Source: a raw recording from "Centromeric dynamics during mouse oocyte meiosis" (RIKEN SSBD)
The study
The collection holds confocal time-lapses of mouse oocytes on SUMO, PIAS ligases (enzymes that promote SUMO attachment), Sgo2 and PP2A at centromeres, and on centromeric cohesion.

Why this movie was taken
It is one of several recordings of oocytes expressing mNeonGreen-PIAS1-CENP-C; others express mNeonGreen-CENP-C without PIAS1, presumably as the comparison. CENP-C is a centromere protein, so the fusion was probably meant to bring PIAS1 to centromeres. Green is the fusion; magenta is H2B-mCherry (chromosomes). One fluorescence panel, no transmitted light: a maximum projection of 10 planes 2.7 µm apart, so depth is lost and objects at different heights can overlap. Field 30 µm, 0.068 µm per pixel. 45 frames about 20.1 min apart, 0 to 882.5 min, but 23 are missing and black, so events can fall in the gaps. The stage at time 0 is not recorded. Whole-field jumps are probably re-centring. Images are smoothed (gamma 0.8) with one fixed contrast per channel; bleaching is uncorrected, so green loss alone is ambiguous. Nobody chose this recording for what it shows.
Question the movie was meant to answer (inferred): in an oocyte expressing PIAS1 fused to CENP-C, how do the chromosomes and the green signal behave over the recording?

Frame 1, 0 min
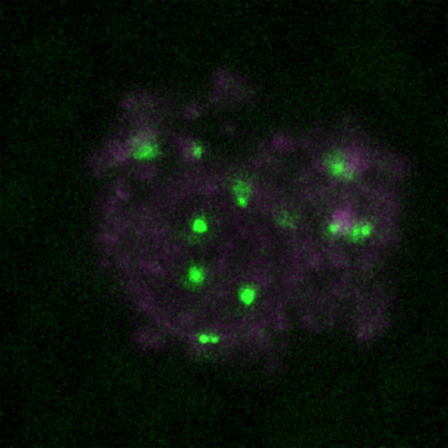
This is the nucleus of a mouse oocyte, probably still intact and in prophase I arrest (the germinal vesicle). H2B-mCherry is spread as a faint haze with denser patches, mostly toward the edge, across a roughly rounded region about 20 µm wide. Within it, a thin H2B rim traces a circle about 13 µm across, which fits chromatin wrapped around the large nucleolus; in mouse germinal vesicles such a ring forms as centromeric heterochromatin gathers at the nucleolar edge (PMC10380668). Companion oocytes imaged with transmitted light show the same rim around a visible nucleolus. This is a germinal vesicle pattern rather than 20 compact bivalents of meiosis I, although no envelope marker confirms it.

In mouse oocytes generally, the envelope breaks down when meiosis resumes, the chromosomes condense, and a spindle aligns the bivalents. Separase then cuts arm cohesin at anaphase I, while Sgo2 and PP2A protect centromeric cohesin so that sister chromatids stay together until meiosis II (PMC5612927). SUMO attachment may influence centromeric proteins, so tethering PIAS1, a SUMO ligase, to CENP-C probably tests what excess local SUMOylation does to chromosome behaviour.

The fusion is already concentrated in about a dozen foci or clusters, several over or beside the nucleolus, some next to dense chromatin and one a clear pair. An oocyte has 40 homologous centromeres, so several foci probably hold grouped centromeres, though projection overlap or incomplete depth could also lower the count. Localisation fits centromeric targeting; it does not show that the ligase is active.

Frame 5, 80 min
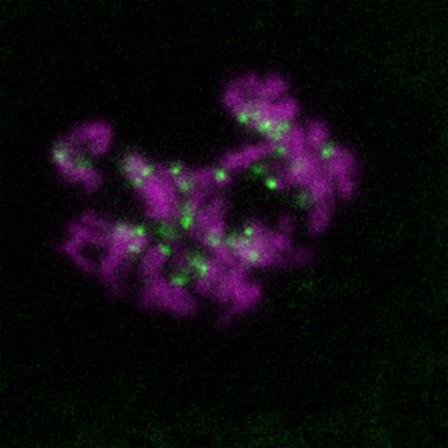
The oocyte has resumed meiosis and condensed its chromosomes. The faint H2B haze persists through 40 min in an increasingly lobed outline, but by 80 min dense, thick chromosome bodies stand against a dark surround. Condensin-driven compaction, known from other oocyte work, probably concentrates the histone, making H2B-mCherry brighter. The fusion's own diffuse haze around the chromatin, steady through 40 min, has also fallen by more than half, as expected if a nuclear pool spilled into the cytoplasm. Both changes fit envelope breakdown between 40 and 80 min, a window with no usable image and no envelope marker. This supports the earlier germinal-vesicle reading.

The chromosomes remain tangled, with no metaphase plate. A looped body and a C-shaped one may be bivalents held by chiasmata, although overlap prevents a count.

Centromere clusters are separating: some fusion foci look stretched or split by 40 min, and by 80 min they are smaller and more numerous, roughly 30, mostly on or beside chromosomes. The fusion therefore stays centromeric through condensation. Individual foci are dimmer, but their summed signal is about the same as before, so dividing each cluster's signal among its centromeres explains most of the change. The brightest early clusters were clipped by the display, so a modest real loss could be hidden.

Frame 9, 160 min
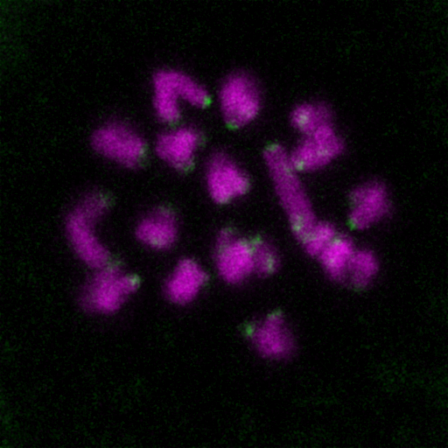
The oocyte has resolved its tangled chromosomes into mostly separate, compact bivalents, fitting prometaphase I. About 16 to 18 bodies are distinguishable, close to the expected 20 given some overlap. Continued condensin-driven compaction and removal of entanglements, probably by topoisomerase II, would explain their shorter, smoother outlines and brighter H2B-mCherry. The group still spans about 20 µm, so the chromosomes have individualised without gathering. No edge-on plate has formed, although a plate viewed along the spindle axis could also look dispersed.

Mouse centromeres lie near chromosome ends, and several bivalents fit this: the V-shaped one carries fusion at both tips, one focus much fainter, and the long rod has foci near both ends, about 5 µm apart. Chiasmata presumably still link these homologs; the rod may be under spindle pull, but no microtubules are labelled.

The fusion remains centromeric but has dimmed markedly. The foci are about as many as at 80 min, yet their summed signal has dropped by half or more, so further declustering does not explain it. Companion oocytes with CENP-C alone keep bright foci through this stage, which favours real loss from centromeres over bleaching, provided they were imaged alike; focus could add to it.

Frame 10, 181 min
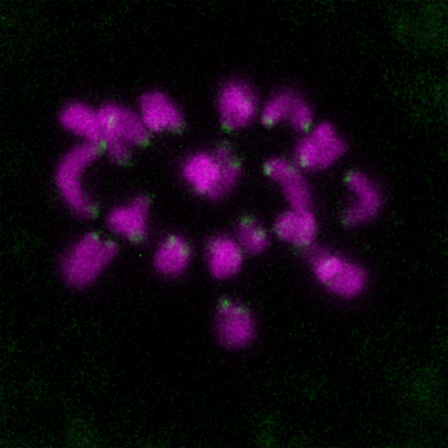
The bivalents are taking up a more ordered prometaphase I arrangement, with many now lying around a largely open centre with their centromeres facing inward. Both fusion-marked tips of the C-shaped bivalent point that way, as do those of the arched bivalent, the C-shaped one opposite and the lowest body; several already did at 160 min. In other mouse oocyte work, chromosomes form a belt around the young spindle, with centromeres toward its microtubules and arms pushed outward, probably by chromokinesins. This ring fits such a belt seen roughly along the spindle axis, but microtubules are unlabelled and one or two bivalents sit inside it.

The group still spans about 20 µm, so it has not compacted. The former straight rod now looks shorter and curved; lost tension or tilting in depth could explain this, so steady bipolar stretch is unproven. The fusion remains centromeric, without clear further dimming, and this orientation shows no obvious defect from tethered PIAS1.

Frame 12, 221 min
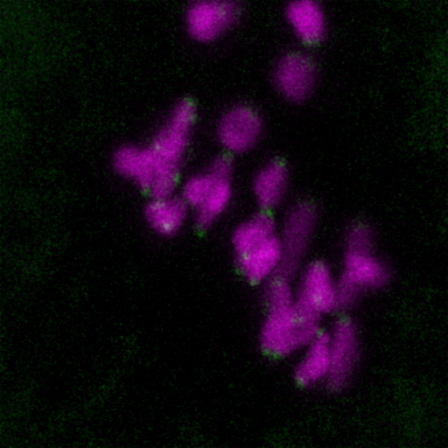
The oocyte has moved from the ring-like belt toward bi-orientation, in which the two homologous centromeres of a bivalent are pulled toward opposite spindle poles. The clearest bivalent, just right of the Y-shaped cluster, now has a thick middle and two drawn-out tips, with fusion foci about 5 µm apart at its ends. That shape fits centromeric pulling resisted by chiasmata and arm cohesin. A few neighbours, including a small rod in the lower group, are drawn out along a similar axis, so a bipolar spindle has probably formed, although microtubules are unlabelled.

Most bivalents form a loose, oblique band roughly across that axis. This could be the earlier belt turned side-on, plus real congression, but the unrecorded interval hides which came first. Alignment is incomplete: several bodies lie apart beyond one side, two cut off by the field edge, and others show no clear stretch. No homologs have visibly separated. The faint fusion remains centromeric, and incomplete alignment at this stage is not itself evidence of a PIAS1 effect.

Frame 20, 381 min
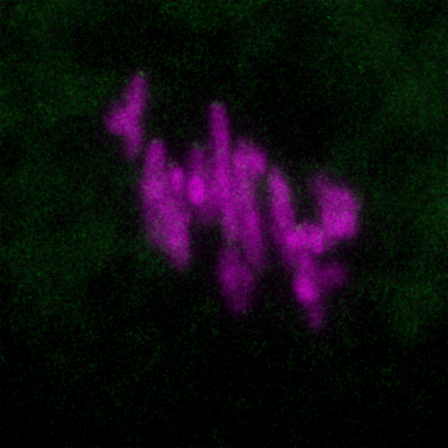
The oocyte carried most bivalents into a side-on metaphase I-like plate by 301 min, but that alignment is less even at 381 min. At 301 min the group spanned about 19 µm, with many bivalents parallel and faint fusion foci at opposite tips, which supports bi-orientation on a bipolar spindle. The bodies that lay apart at 221 min had apparently joined it.

By 381 min the bivalents remain roughly parallel but are staggered, spreading along their shared axis over about 17 µm, up from about 11 µm. One lies apart at the upper-left end, and several are long and thin. Strong kinetochore pulling, uneven alignment or weakening arm cohesion could each contribute, though overlap may lengthen some bodies. No two homolog sets have formed, so anaphase I is not established.

The fusion is now barely detectable at a few tips, while cytoplasmic haze persists. Centromeric loss is possible, but bleaching, focus or exchange with the cytoplasmic pool could also explain this.

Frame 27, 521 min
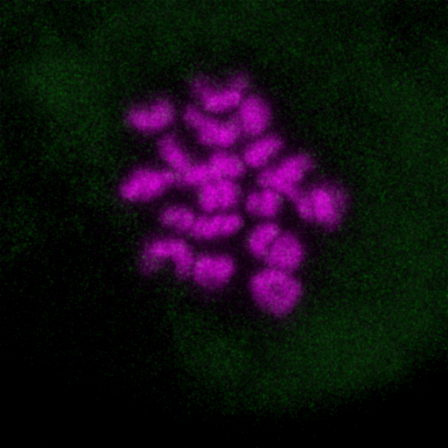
The oocyte first regathered its staggered bivalents, then came to show a dispersed, disc-like set of about 19 or 20 compact chromosome bodies. The side-on band had shortened along the rod axis to about 15 µm at 421 min and 10–11 µm at 461 min, with long, parallel bivalents in line, so metaphase I alignment had recovered from 381 min. The likeliest reading of 521 min is that the spindle turned or tilted, so the plate is seen roughly along its axis: the group still spans about 16 µm, and bivalents stretched toward the poles would be foreshortened to 2–4 µm.

Anaphase I in the unrecorded 60 minutes is an alternative, since twenty bodies would also fit sister-chromatid pairs left in the egg. However, anaphase should roughly halve the H2B-mCherry in the retained set, whereas its total is at least as high as at 381–461 min, and no second set is visible. Projection affects that total, so this favours intact bivalents without proving them.

The fusion haze leaves a zone around the chromosomes nearly clear, perhaps the spindle, and ends on one side at a smooth curve within about 10 µm of them, probably the oocyte surface. That would place the spindle near the cortex, as polar body formation requires.

Centromeric foci are close to the detection limit: a few faint spots lie on the chromosomes, slightly more than background would give. Since haze persists while the foci fade, bleaching alone is a poor explanation, favouring some centromeric loss or exchange.

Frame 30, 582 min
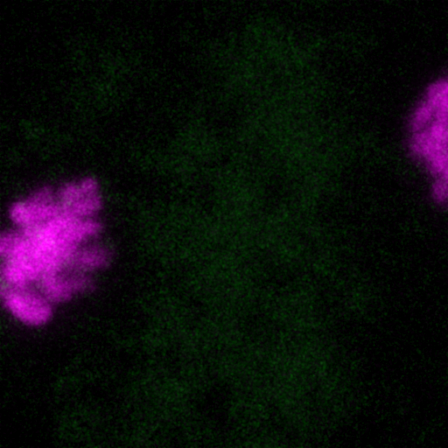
The oocyte has very probably gone through anaphase I: homologous chromosomes have separated into two compact sets with about 20 µm of open space between them. In other mouse oocyte work, separase cleaves arm cohesin, chiasmata resolve, and the spindle pulls homologs apart and elongates. The more fully visible set has a dense core and ragged projections toward its partner, fitting arms trailing behind poleward-moving centromeres. Both sets are clipped by the field edges, the partner much more, so their chromatin cannot be compared.

This weakens the 521 min alternative of completed anaphase and favours a tilted metaphase I plate. Separation therefore probably began after 521 min, in a gap with no usable images, roughly 7.5–9 h after presumed envelope breakdown.

No chromosome bridge or laggard is visible between the sets, so tethered PIAS1 did not block homolog separation, though sister cohesion cannot be judged. The fusion is mostly haze; a few weak spots on the fuller set may be the last centromeric signal, but they lie at the detection limit and dense chromatin could contribute. Polar body extrusion is not visible.

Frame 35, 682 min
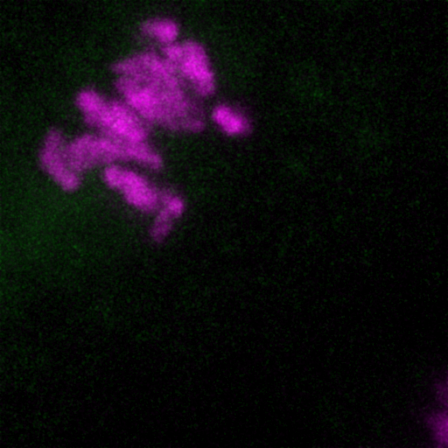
The oocyte has probably entered prometaphase II: the compact anaphase I set has opened into individual, still-condensed chromosomes, without an interphase nucleus in this frame. In mouse oocytes generally, Cdk1 activity rises again soon after anaphase I and a new spindle forms, while Sgo2–PP2A has protected centromeric cohesin. The set now spans about 15 µm, with rods roughly 2.5–4 µm long, several lying parallel across an uneven band, as if starting to align. One two-lobed body lies apart, and another small one trails at an end.

The two-lobed rods could be sister pairs joined at their centromeres. Overlap prevents a count, and without centromere foci, single chromatids from early cohesion loss cannot be excluded.

A second chromatin mass at the field edge, over 20 µm away, is probably the partner set, perhaps in the first polar body, though no membrane is visible. The fusion remains only as cytoplasmic haze, stronger on one side of the chromosomes, so centromeric PIAS1 cannot be assessed.

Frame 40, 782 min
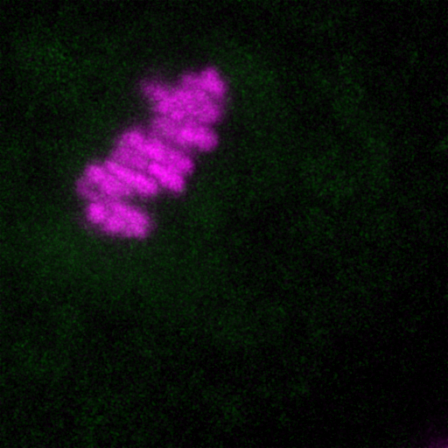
The egg has gathered its chromosomes into a metaphase II-like plate, about 100 minutes after they were loosely scattered. At 702 min one small body and a rounder one still flanked the group on opposite sides; by 722 min neither was clearly apart, so both had probably congressed. The rods then lay increasingly parallel. The band narrowed mainly between 762 and 782 min, to about 5 µm thick and 13 µm long, although a tilting spindle could exaggerate that step.

Several rods run across the plate and look two-lobed, as sister chromatids joined near their centromeres would when pulled toward opposite poles. Because single chromatids rarely hold such alignment, this favours retained centromeric cohesion in most chromosomes, despite the fusion's early presence, but does not exclude a few unpaired ones.

The partner set showed a diffuse H2B-mCherry mass with a denser core at 702 min, suggesting polar body chromatin, though defocus could contribute. The fusion remains haze without centromeric foci.

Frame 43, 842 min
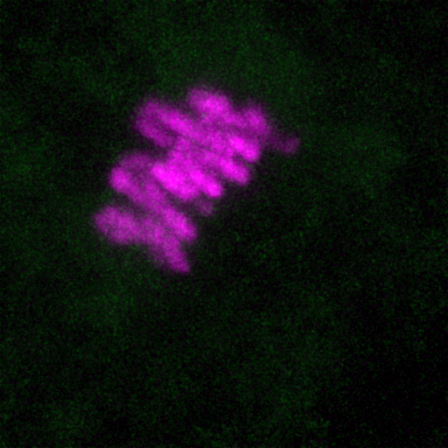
The egg holds its condensed chromosomes in a metaphase II-like array, but the array has become broader and more uneven than the tight plate at 782 min. By 822 min it had loosened into staggered rods with gaps, and two compact bodies stood apart on opposite sides. At 842 min those two are no longer distinct, yet the band is about 7–9 µm thick and still roughly 13 µm long. A spindle tilt of only 15–20° could widen a disc-shaped plate this much without visibly shortening the rods, although chromosomes oscillating or losing alignment would look similar.

Most rods remain parallel and no two sets have formed, so anaphase II is not evident; unfertilised mouse eggs normally arrest here, with Emi2 restraining APC/C. The small faint body beside one end could be a single chromatid, or a chromosome partly outside the imaged depth. The widening makes the 782 min case for widespread sister cohesion less secure. The fusion still shows only haze, so local PIAS1 action cannot be judged.

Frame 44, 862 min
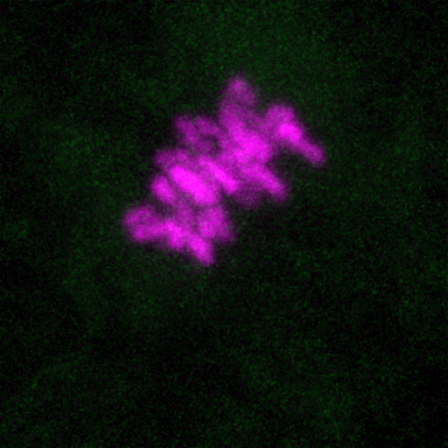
The egg remains in an imperfectly aligned metaphase II-like state rather than beginning anaphase II. The chromosome array is still roughly 13–14 µm long and about 7 µm thick, no wider than at 842 min, but its edges are more ragged. The central rods stay nearly parallel, while a dim body at one end now projects at a different angle and gaps open between neighbours. Such rearrangement fits chromosomes shifting on a spindle that still holds the group together, although spindle tilt would also expose gaps; microtubules are unlabelled.

Near the position expected for the small faint body seen at 842 min, a rod now tapers outward. That body was probably the end of a chromosome rising into the imaged depth, which weakens the single-chromatid reading. A dim forked body on one flank may be a sister pair with splayed arms, but overlap could mimic it. The tight 782 min plate has not returned, which leaves alignment, and perhaps cohesion, in doubt. The fusion remains haze, so this cannot be tied to centromeric PIAS1.

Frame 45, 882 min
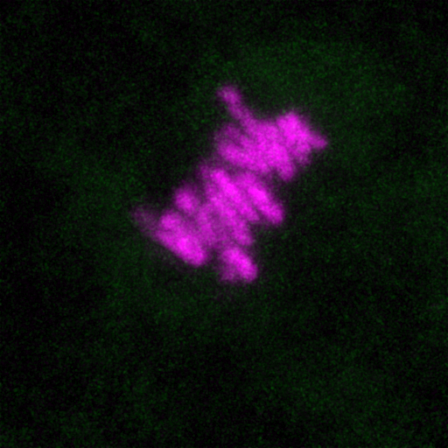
The egg ends the recording with its metaphase II-like array held but not tightly aligned. The rods are nearly parallel again and the flanks look tidier, yet the main band has hardly narrowed since 862 min, staying about 7 µm thick and 13 µm long. From its widest at 822 min it has drawn in only slightly, and the tight plate of 782 min has not returned. Kinetochore-microtubule pulling probably still centres and orients most chromosomes, and their persistent alignment favours sister cohesion in most of them, although a small spindle tilt could account for these differences.

Alignment remains incomplete. The dim body at one end is now a thin projection nearly parallel to the rods, probably an arm or off-plate chromosome, though a single chromatid is possible. Another body sits beyond the opposite face, and the forked one is no longer distinct.

No anaphase II separation is visible as the recording ends. Early PIAS1 fusion at centromeres therefore did not prevent homolog separation or a metaphase II-like array. The fusion shows only haze, whereas CENP-C alone still marks centromeres late in its companion recordings, so the loss is not simply what happens to CENP-C in these eggs. Whether PIAS1 caused the imperfect alignment remains unknown from one oocyte.

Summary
The oocyte resumed meiosis, very probably completed homolog separation, and ended with chromosomes in a metaphase II-like array. At 0 min, diffuse chromatin with a rim around the nucleolus fitted an intact germinal vesicle, with PIAS1-CENP-C in about a dozen foci. By 80 min the chromosomes had condensed, the nuclear haze was gone and centromere clusters had split. Bivalents were mostly distinct by 160 min. At 181 min they formed a ring with many centromeres facing inward, and at 221 min one was stretched between its two centromeres. A side-on metaphase I-like band formed by 301 min, became staggered by 381 min and had regathered by 461 min. The disc at 521 min was probably a tilted plate near the oocyte surface. Two well-separated sets at 582 min indicate anaphase I, presumably driven by separase cutting arm cohesin and spindle forces, none of which was labelled. The retained set opened into rods by 682 min and formed a plate by 782 min. It had loosened by 822 min and narrowed only slightly by 882 min, without visible anaphase II.

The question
The movie answers this partly. PIAS1-CENP-C marked centromeres strongly until 80 min, then at about half that summed signal or less at 160 min and faintly at 301 min; foci were barely detectable at 381 min, near the detection limit at 521–582 min and absent from 682 min. Its early presence did not prevent condensation, bivalent individualisation (160–181 min), signs of bi-orientation (221–301 min), homolog separation (582 min) or a metaphase II-like array (782–882 min). Mostly parallel rods favour retained sister cohesion, but do not prove it. In three companion oocytes with PIAS1-CENP-C the foci also faded almost to background, whereas in two with CENP-C alone they remained clear late in meiosis. The movie cannot show whether PIAS1 was active, whether SUMOylation changed, or whether imperfect alignment was an effect. That needs more oocytes scored in both groups. Gaps hide the onset of anaphase I.

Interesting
1. The fusion lost its centromeric foci while cytoplasmic haze persisted, and the haze looks stronger at 521 than at 181 min. The loss recurs with PIAS1 but not with CENP-C alone, so bleaching is an unlikely sole cause if imaging matched. Release, exchange with the cytoplasmic pool or turnover could explain it; in one companion the foci faded without brighter haze. I am fairly sure of the contrast, not its cause. Photobleaching recovery, CENP-C antibody staining at matched stages and catalytically inactive PIAS1 would separate these.

2. At 181 min many bivalents surrounded an open centre with centromeres inward. This fits the prometaphase belt at the rim of the future spindle equator in mouse oocytes (PMC12457643), perhaps with arms pushed outward. The geometry is clear, the mechanism a guess. Imaging labelled microtubules and inhibiting chromokinesins would test it.

3. The metaphase II-like plate thickened from about 5 µm at 782 min to nearly 8 µm at 822 min, then stayed near 7 µm. Chromosome oscillation, spindle tilt or weakened cohesion could explain this; my confidence in real loss of alignment is low to moderate. Faster three-dimensional imaging with spindle and kinetochore markers, then chromosome spreads to find single chromatids, compared with CENP-C-only controls, would decide.

